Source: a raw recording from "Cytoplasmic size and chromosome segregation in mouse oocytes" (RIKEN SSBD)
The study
The authors artificially halve or double the cytoplasm of mouse oocytes, film them alongside controls, and test whether cytoplasmic size affects the acentrosomal spindle and chromosome segregation in meiosis I.

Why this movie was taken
It is one of many recordings made to compare oocytes of different cytoplasmic size. Whether this oocyte is halved, doubled or control was not recorded. Confocal. Left panel: fluorescence, maximum projection of 11 planes 4 µm apart; green (EGFP channel) is probably spindle microtubules and magenta (mCherry channel) probably chromosomes, both inferred because the archive names no markers. Right panel: transmitted light, middle plane only. 0.119 µm per pixel; the field is 53 µm and may not hold the whole cell. 199 frames, about 5.04 min apart, 0 to 998.4 min; the stage at the first frame is not recorded. 21 frames are missing and black. Jumps of the whole field are probably the microscope re-centring on the chromosomes. Contrast is fixed per channel for this movie, so a weak channel can be mostly background; bleaching is uncorrected. Nobody chose this recording for what it shows.

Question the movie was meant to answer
How do the spindle and chromosomes behave during meiosis I in this oocyte, and when does anything change?

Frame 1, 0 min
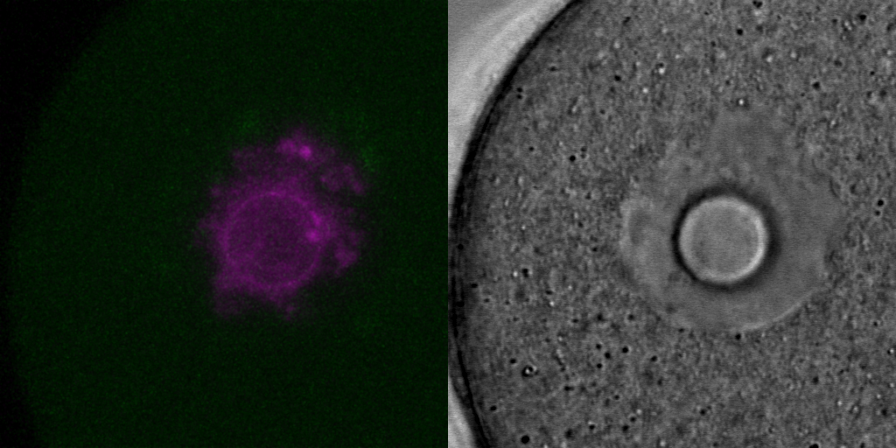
This is a fully grown mouse oocyte poised at the entry to meiosis I. Its large nucleus, the germinal vesicle, holds paired homologous chromosomes (bivalents) around a compact nucleolus. In mouse oocytes generally, Cdk1 activation condenses the chromosomes and dismantles the nuclear envelope. With no centrioles, many microtubule-organizing centres and chromatin-driven nucleation then build a spindle that must sort itself into two poles, align the bivalents, move to the cortex and send half the chromosomes into a small polar body. The study asks whether cytoplasmic volume alters the spindle's form and its accuracy, since a larger cytoplasm may supply more material but dilute nuclear factors.

Here the nucleus is still a granule-free territory about 25 µm across, with the spherical nucleolus, about 10 µm, intact inside. The probable chromatin marker rims the nucleolus, as in the "surrounded nucleolus" state of competent oocytes, with brighter clumps that are probably heterochromatin or condensing bivalents. Its haze may be unbound histone reporter. The nuclear border is scalloped, but it keeps granules out and the microtubule marker is dimmer inside it, so the envelope is probably still intact. No spindle exists; faint patches of microtubule marker beside the nucleus may be early organizing centres. The visible cortex curves like a cell about 90 µm across, large for a mouse oocyte, so this may be an enlarged one, although only an arc is in view.

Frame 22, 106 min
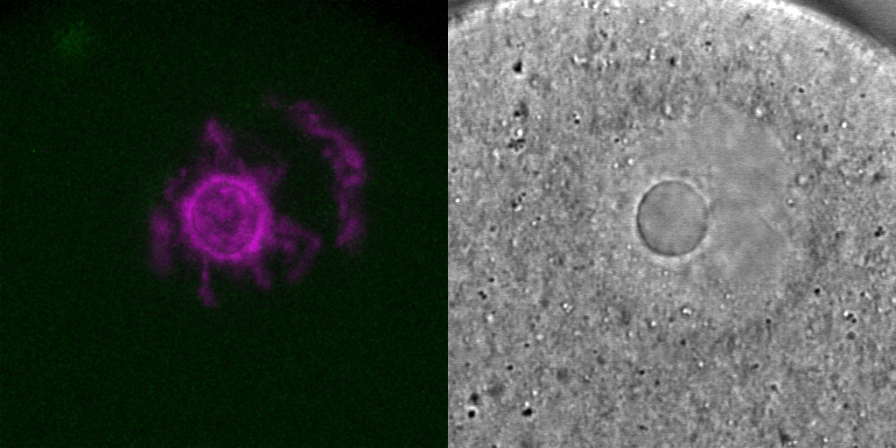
The oocyte is now entering meiosis I: its nuclear envelope has most likely broken down between 91 and 106 min. Until then the nucleus stayed intact and its scalloped outline rounded up.

By 106 min the sharp nuclear border has dissolved into a blurred, granule-poor area that cytoplasmic organelles have not yet filled, and this area excludes the diffuse microtubule marker less than before. The haze of the probable chromatin marker has gone, as expected if unbound reporter leaks out, leaving brighter, thread-like chromatin that is condensing. One band curves along the former nuclear edge, probably still tethered to envelope remnants, while the rest clings to the nucleolus. The nucleolus has shrunk from about 11.5 to 8.5 µm, losing roughly 60% of its volume, so it is probably disassembling as Cdk1 activity rises.

No spindle surrounds the chromosomes yet; microtubule signal there amounts to a few wisps barely above background. The original perinuclear patches faded by about 60 min, and a dim patch now lies about 20 µm from the chromatin in the cytoplasm, possibly an organizing centre.

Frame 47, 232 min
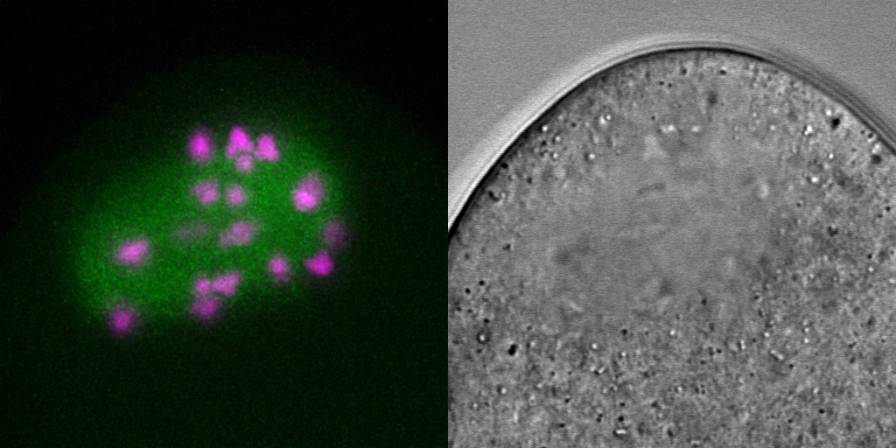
The oocyte is now in prometaphase, with a large microtubule mass in place but its bivalents not yet aligned. The nucleolus was already gone by 111 min, as its chromatin collapsed into a dense clump; the band once at the nuclear edge joined it by 126 min. Probable microtubule signal began to rise at the chromatin between 111 and 121 min, climbed steeply from 126 min and had nearly levelled off by 156 to 166 min. It was most likely nucleated around the chromatin by Ran-GTP and organizing centres, and compact bivalents separated as it grew. The distant patch stayed about 16 to 17 µm away until 121 min, was 11 µm away at 126 min and was absorbed into one end of the mass between 131 and 146 min, so it was probably an organizing centre drawn in to join the spindle.

By 156 min the mass already spanned about 30 µm, and many bivalents had been carried to its surface. Since then they have mostly rearranged. At 232 min many cross the middle, but others lie toward both ends. The mass is elongated with broad, unfocused ends, so bipolarity is plausible but unproven. Scattered bivalents suggest that stable, balanced kinetochore attachments are still incomplete. The spindle's near side still lies about 11 µm below the cortex.

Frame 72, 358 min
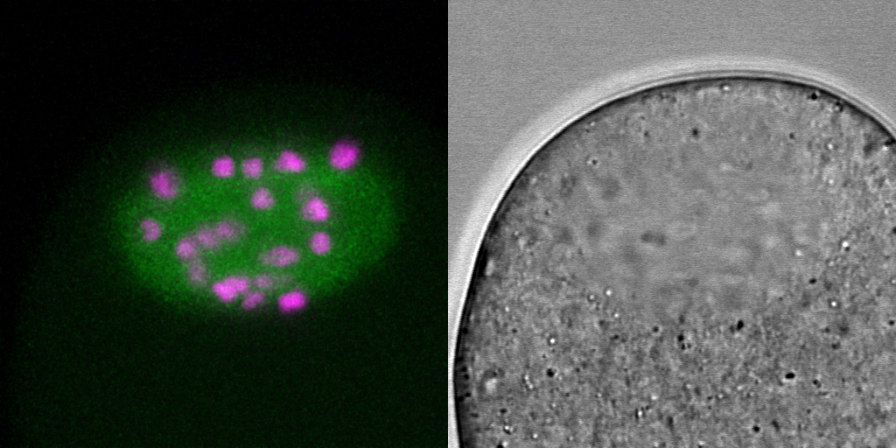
The oocyte is still in prometaphase, about 250 to 265 min after probable envelope breakdown, but its spindle has begun to move toward the cortex. The gap between the spindle's near side and the cortex narrowed from about 11 µm at 232 min to 8 µm by 328 min and has held there. Over the same period the deeper end swung up, so the spindle now lies nearly parallel to the cortex. In other work mouse oocyte spindles generally travel pole-first before anaphase (PMC6168559); nothing here reports the actin that usually drives this.

Between 252 and 272 min the spindle was longest, roughly 40 µm, and had shrunk to about 33 µm by 338 min, although tilting within the projection could account for part of this. The bivalents drew in with it, from about 32 to 23 µm of the long axis by 333 min. Several central ones were drawn into bars along that axis at 252 to 272 min and again at 338 min, as expected if opposite poles pull on homologous kinetochores. This supports a bipolar spindle with broad, weakly focused ends.

Yet no equatorial group forms, and at 358 min bivalents are spread along the spindle, many at its periphery. Attachments are probably being made, destabilized and remade, as is common in mouse oocytes. The spindle checkpoint may be delaying segregation, but nothing here reports its activity.

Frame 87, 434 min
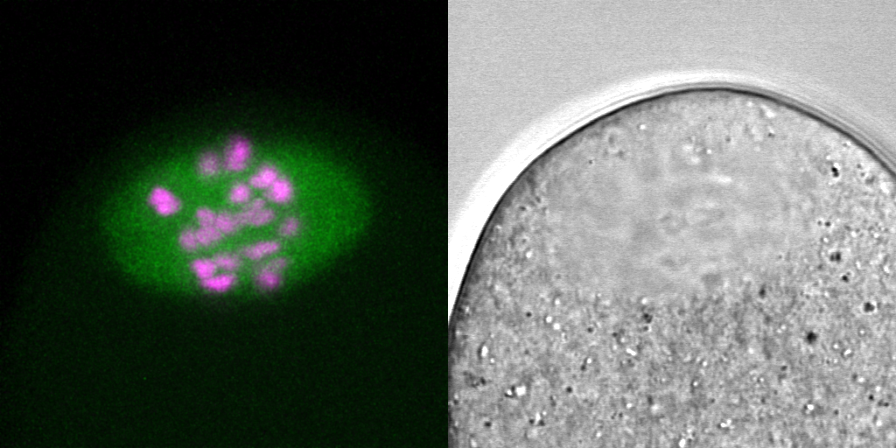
The oocyte is now congressing its bivalents: after hours of unsettled movement, most have gathered into a broad equatorial band, so the spindle is moving toward metaphase I. Until 393 min they still occupied about 23 µm of the spindle's long axis. By 408 min the end away from the later straggler had cleared, and by 424 min nearly all lay within about 12 µm, where they remain at 434 min.

The spindle stayed near 30 to 33 µm long, so the bivalents moved along it rather than being gathered by its shortening. Both ends are now largely free of chromosomes, and several central bivalents form bars along the axis, strengthening the case for bipolar pulling. Probably more kinetochores now hold stable end-on attachments, helped by chromosome-arm motors.

One bivalent, probably the same since 383 min, remains off the band toward one pole, perhaps incorrectly attached, and the plate is still loose. Meanwhile the whole spindle crept closer to the cortex, from about 8 to 6 µm, so its positioning advanced while alignment was incomplete. Anaphase has not begun.

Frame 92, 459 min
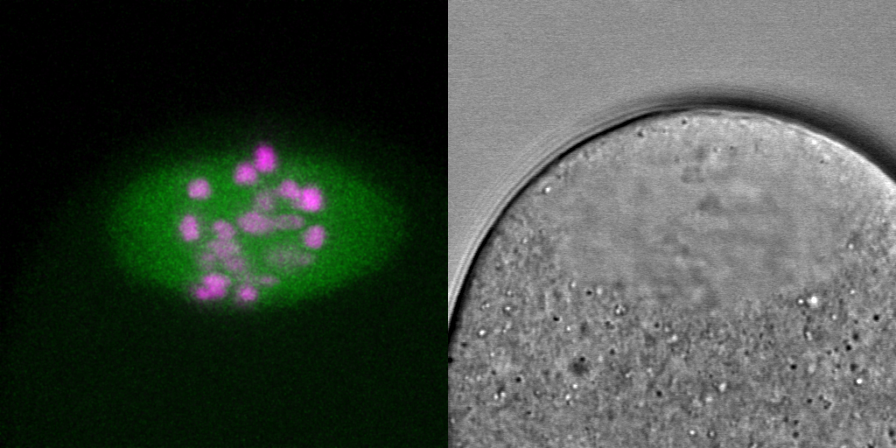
The oocyte has not consolidated its plate: its bivalents stay in a loose central zone about 16 to 17 µm wide, so the spindle is not yet at a settled metaphase I. The straggler is less isolated, because others now lie at nearly its level. On the opposite side, a bivalent at the edge of the band moved toward the other pole at 444 to 449 min and was partly back in line by 459 min. Such excursions probably reflect attachments being released and remade, with pulling from both poles still unbalanced. Bars along the axis persist in the centre, while compact bivalents ring the periphery.

The spindle tilted and swung back between 439 and 459 min, and lengthened by about 3 µm with more tapered ends. Some pole focusing is possible, although rotation in depth would also change its projected shape. It lies roughly parallel to the cortex and held its distance at about 6 µm, so its approach paused over these 25 minutes. No anaphase is evident.

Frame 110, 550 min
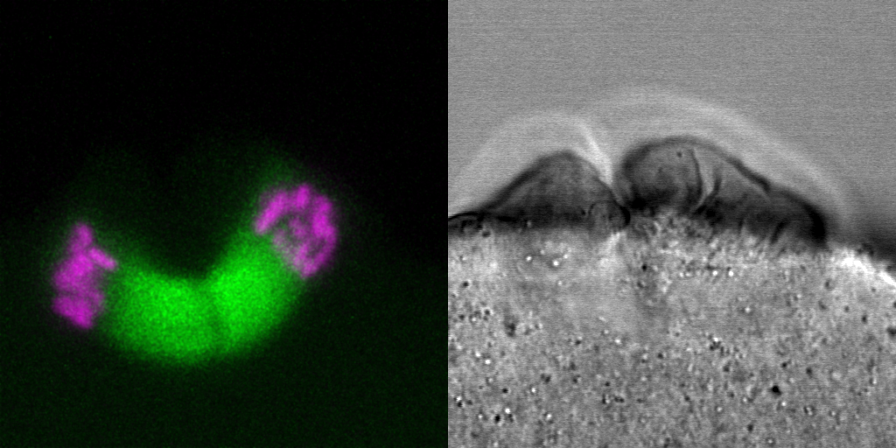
The oocyte has separated its homologues in anaphase I and begun cytokinesis. Its band of bivalents tightened from about 16 to 10 µm by 519 to 529 min, with stretched bivalents lying side by side, as the spindle shortened by about 4 µm. This compact metaphase plate lasted perhaps only 10 to 15 min. By 534 min homologues had parted into two groups about 14 µm apart, roughly 7 hours after probable envelope breakdown. This implies separase has cut arm cohesin, probably once the checkpoint was satisfied.

The spindle reached about 4 µm from the cortex before anaphase, then lengthened to nearly 40 µm, so pole separation contributed. By 550 min the chromosome groups are compact and about 26 µm apart. No chromosome is isolated between them, though one arm trails inward; exact segregation cannot be judged. Microtubules now form a dense central spindle, crossed by a faint dark line that probably marks antiparallel overlap.

Because the spindle lay parallel to the cortex, the cortex flattened over it at 534 min and then formed two organelle-poor bulges. A cleft now indents between them and the central spindle bends inward, probably pushed by a one-sided actomyosin furrow. Paired protrusions over a parallel spindle are known from mouse anaphase II (PMC6168559). Which group will enter a polar body is still unclear.

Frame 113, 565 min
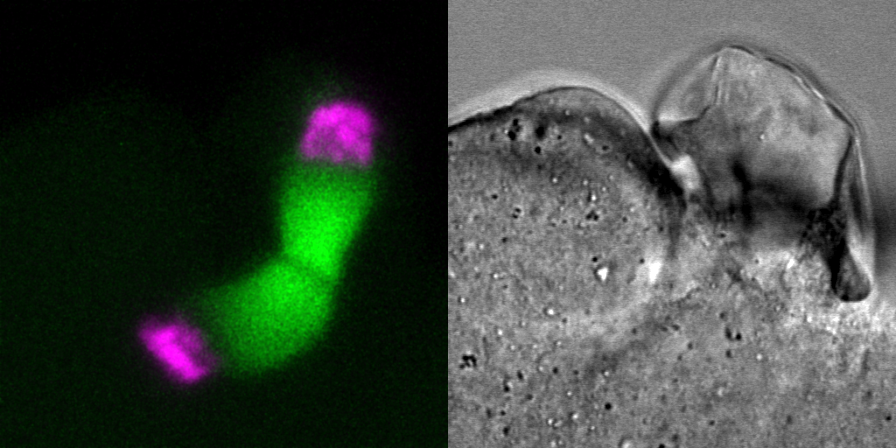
The oocyte has resolved its symmetric division in favour of one side: one chromosome group is being pushed out in the forming first polar body while the other stays in the egg. At 550 min both groups lay beneath cortical bulges. By 560 min the spindle had swung steeply relative to the cortex, carrying one group into the larger bulge and the other deeper into the cytoplasm. The losing bulge became a rounded shoulder filled with organelles, probably by cytoplasmic inflow as its cortex relaxed. In activated mouse eggs at anaphase II, furrow ingression and the attraction of both chromatid sets to the cortex make a parallel spindle unstable, so it rotates to either side by chance (PMC8448345); the same may be happening here, but neither force is imaged.

The groups moved from about 26 to 32 µm apart, so anaphase B was probably continuing, although tilt could contribute. Both groups became denser, with no obvious lagging chromosome.

The central spindle now has a waist at its dark midline, inside the neck of the large, roughly 25 µm-wide protrusion, so the furrow is probably squeezing it towards a midbody. Microtubules still cross the neck, and abscission is not evident.

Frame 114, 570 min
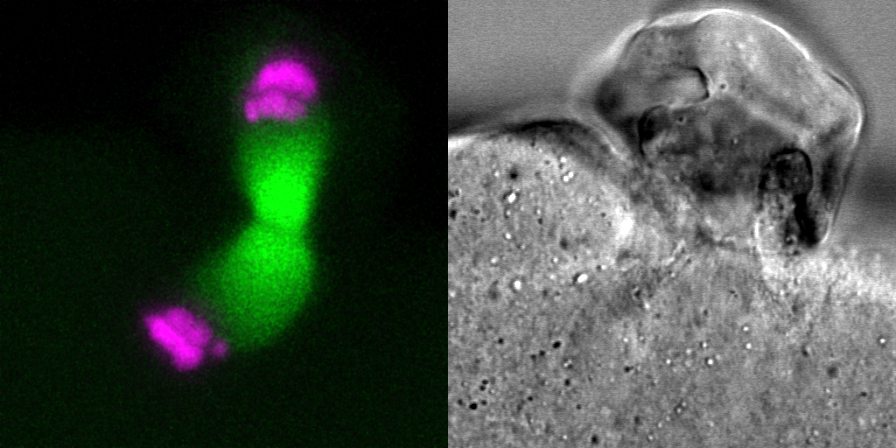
The oocyte is now pinching its central spindle while chromosome separation has paused. The groups remain about 32 µm apart, so spindle elongation is at or near its end. The whole spindle swung a further 15° or so, making the polar-body half stand nearly upright in the protrusion, while the egg half still curves away beneath the neck.

The midzone waist narrowed only slightly, from roughly 7 to 6 µm, but is now indented on both sides, so the furrow probably no longer presses from just one. Microtubule signal intensified just outside the waist, probably because constriction packs antiparallel bundles together. The neck is still bridged by microtubules.

The losing shoulder sank by a few micrometres, consistent with its cortex relaxing as the other side is extruded. The protrusion's membrane is folded and lobed, suggesting active cortical contraction.

Both chromosome groups look less uniform: the outer one shows a gap across it, and a small piece protrudes from the egg group. Rotation may simply be revealing separate chromosomes, so this is not evidence of missegregation.

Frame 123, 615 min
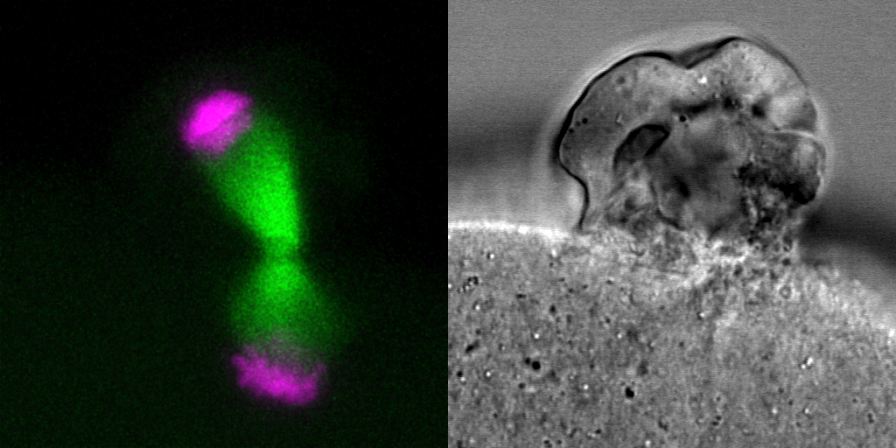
The oocyte is in late cytokinesis: its polar-body neck is tightening while the egg-side half of the spindle swings into line beneath it. The spindle's waist narrowed from about 6 to 4 µm, mostly before 595 min, and a dark midline still crosses it. The furrow is therefore probably compacting the antiparallel overlap into a midbody, but microtubules still bridge the neck and abscission is not evident.

The egg chromosomes began about 12 µm to one side of the neck and now lie directly below it. The shoulder beside the neck subsided over the same period, so relaxing cortex and cytoplasmic flow probably released the bend. The groups are again about 31 µm apart; the dip to 28 µm at 595 to 605 min is probably tilt.

The egg-side microtubules now look shorter and dimmer near the chromosomes, perhaps through early disassembly. Both sets stay condensed. The egg set turned into a ragged band about 10 µm wide, without forming a nucleus, as expected when oocytes pass directly toward meiosis II.

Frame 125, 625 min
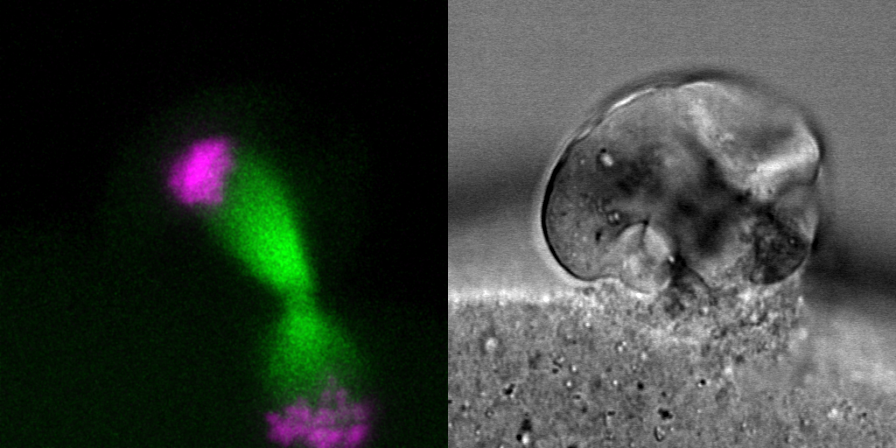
The oocyte remains in late cytokinesis, with the polar body still tethered through a microtubule bridge while the egg's chromosomes begin to spread apart. Over 10 minutes the waist narrowed only slightly, from about 4 to 3.5 µm, so constriction is slow. The dimmer midzone persists, though its line is less crisp, and abscission is not evident.

The polar body's cortex is reshaping faster than the neck: its notched, two-lobed outline became a rounder dome with folds on one flank and a small rounded lobe at its base. Shifting actomyosin tension is the likely cause. The spindle tilted about 12° as a unit over the same period, probably carried by these changes. The groups measure roughly 32 to 33 µm apart, too small a change to claim renewed elongation.

The egg set went from a ragged band to separate clumps across about 12 µm, while the outer set stayed compact. Probably individual chromosomes are losing their shared anaphase organization as egg-side microtubules weaken, before a meiosis II spindle forms; tilt may also help reveal them.

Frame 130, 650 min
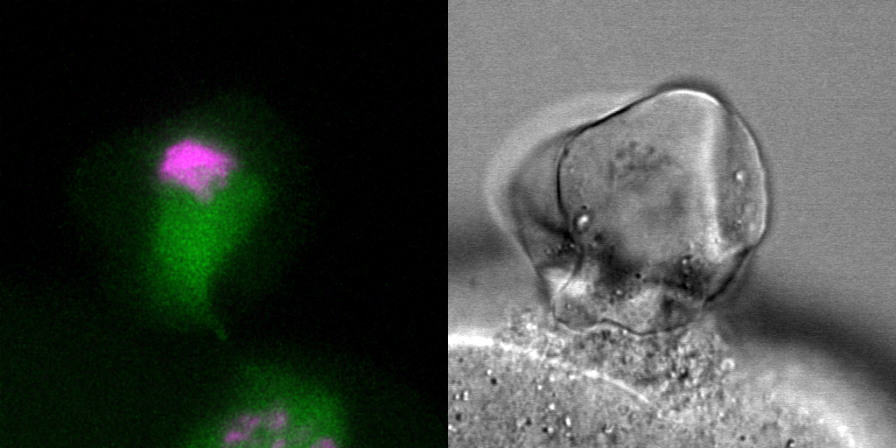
The oocyte has most likely severed the microtubule bridge to its polar body, so cytokinesis is nearly complete. The slow constriction noted earlier gave way to rapid thinning: the waist went from about 3 µm at 630 min to roughly 2 µm at 635 min and a faint thread at 640 min. By 650 min a gap separates a thin tail on the polar-body side from the egg's microtubules. Midzone disassembly probably accompanied furrow closure, because polar-body microtubules also dimmed and splayed. Final membrane abscission cannot be judged; a fine bridge could persist.

As the bridge thinned, the two chromosome sets moved apart again, from about 33 µm at 625 min to about 39 µm at 640 min. With so few microtubules left in the bridge, the two cells probably drew apart as their link weakened, although renewed sliding cannot be excluded.

The egg chromosomes loosened from clumps across 12 µm to distinct bodies across about 16 µm by 640 min, without forming a nucleus. At 650 min they lie within a broad microtubule cloud rather than along its far edge, so renewed chromatin-driven assembly toward a meiosis II spindle is probably starting, although tilt could contribute and the set is cut off by the field. The polar-body chromosomes stay compact.

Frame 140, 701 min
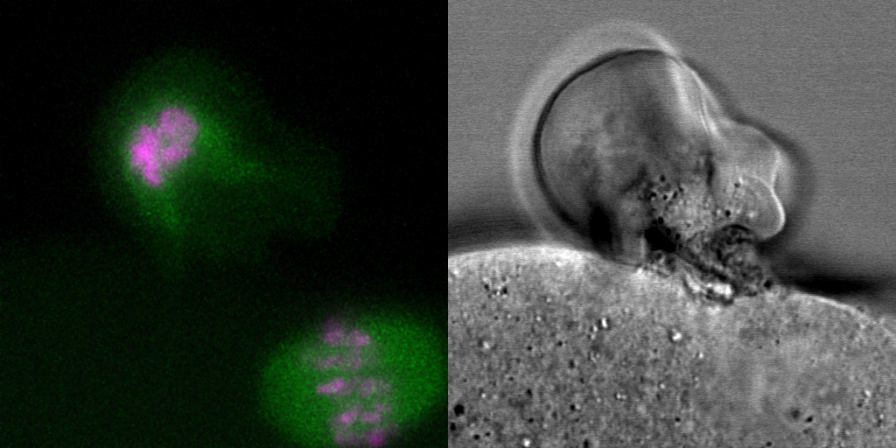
The egg has gone straight into meiosis II: its chromosomes are now ordered within a compact barrel-shaped spindle, supporting the renewed assembly suggested at 650 min. They lay mostly outside the field from 666 to 676 min, so the exact timing of alignment is unknown. From 686 min they reappear as short streaks, and by 701 min they form a band about 9 µm deep, arranged in rows of two bodies side by side along the spindle's long axis. These are probably sister chromatids under bipolar tension, although separate chromosomes are possible, and one frame cannot establish anaphase II. The spindle lies just beneath the cortex, roughly parallel to it, as in mouse metaphase II eggs.

The polar body is losing its anaphase spindle. Its tail vanished by 676 min, and the remaining microtubules dimmed and splayed into two arms around chromatin that loosened into two lumps. Its larger lobe also tipped over to rest against the egg by 686 min, probably freed by the lost bridge and reshaped by cortical contraction.

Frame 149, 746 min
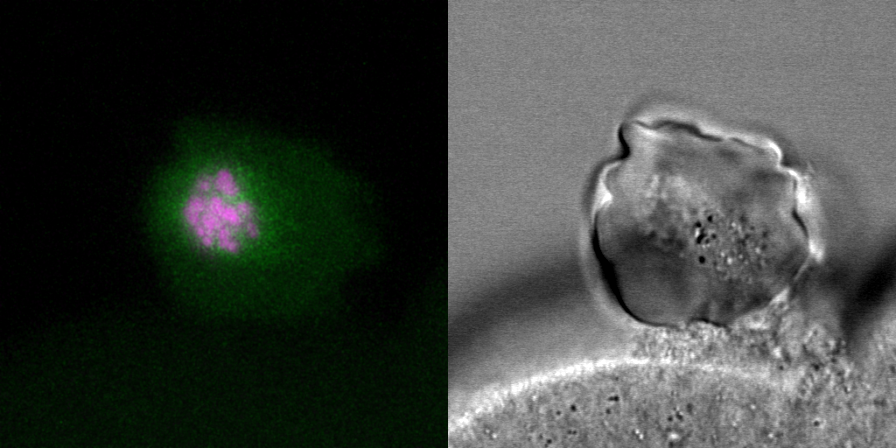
The egg appears to be holding at metaphase II while it leaves view: through 716 min most of its chromosomes stay in a central two-column band. One lay off the band toward the visible pole at about 711 min and was not seen apart at 721 min, so small oscillations probably continue. At 726 min the nearest chromosomes still lie about 7 µm from the visible pole, so anaphase II is not evident. The spindle is almost entirely outside the field by 731 min, and its later behaviour is unknown. From about 711 min the egg cortex over it bulged beside the polar body, forming a deep cleft by 726 min. In mouse eggs, Ran-GTP from chromosomes organizes an actin cap, which probably shapes this bulge, although rotation of the egg could also bring it into view.

In the polar body, the two microtubule arms gave way by 716 min to a weak halo, so its anaphase spindle has largely disassembled. Its chromatin loosened from two lumps into small, still-condensed bodies across about 10 µm, with no sign of a nucleus. The outer cell's folded lobes merged into one rounder, scalloped outline, probably through cortical contraction. Granular material still lies between it and the egg, so membrane abscission remains unproven.

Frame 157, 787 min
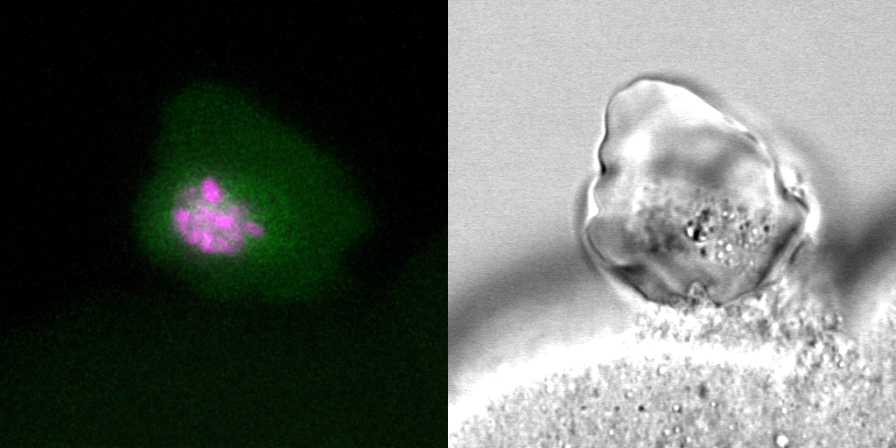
The polar body reshaped its cortex once, quickly, and then nearly held still. Between 751 and 761 min its flattened, scalloped outer face swelled into a smooth, tapering dome, while folds deepened on its egg-facing side. The granules and chromosomes kept roughly the same relative positions, so the whole cell probably did not simply roll over. More likely, actomyosin tension dropped locally and cytoplasm flowed into the slackened region; the new bulge is organelle-poor but contains diffuse microtubule-marker signal.

Inside, the weak microtubule halo around the chromosomes faded further, consistent with continued disassembly, although bleaching may contribute. The chromosomes stayed clustered, about 9 to 11 µm across, but by 771 to 787 min the small bodies were less separate, merging into a lumpy mass with a few projecting pieces. Clumping or early decondensation could explain this, as could tilt in projection; no smooth nuclear outline has formed.

The granular material still lies against the egg, so abscission remains unproven. The egg's meiosis II spindle is out of view, so its state is unknown.

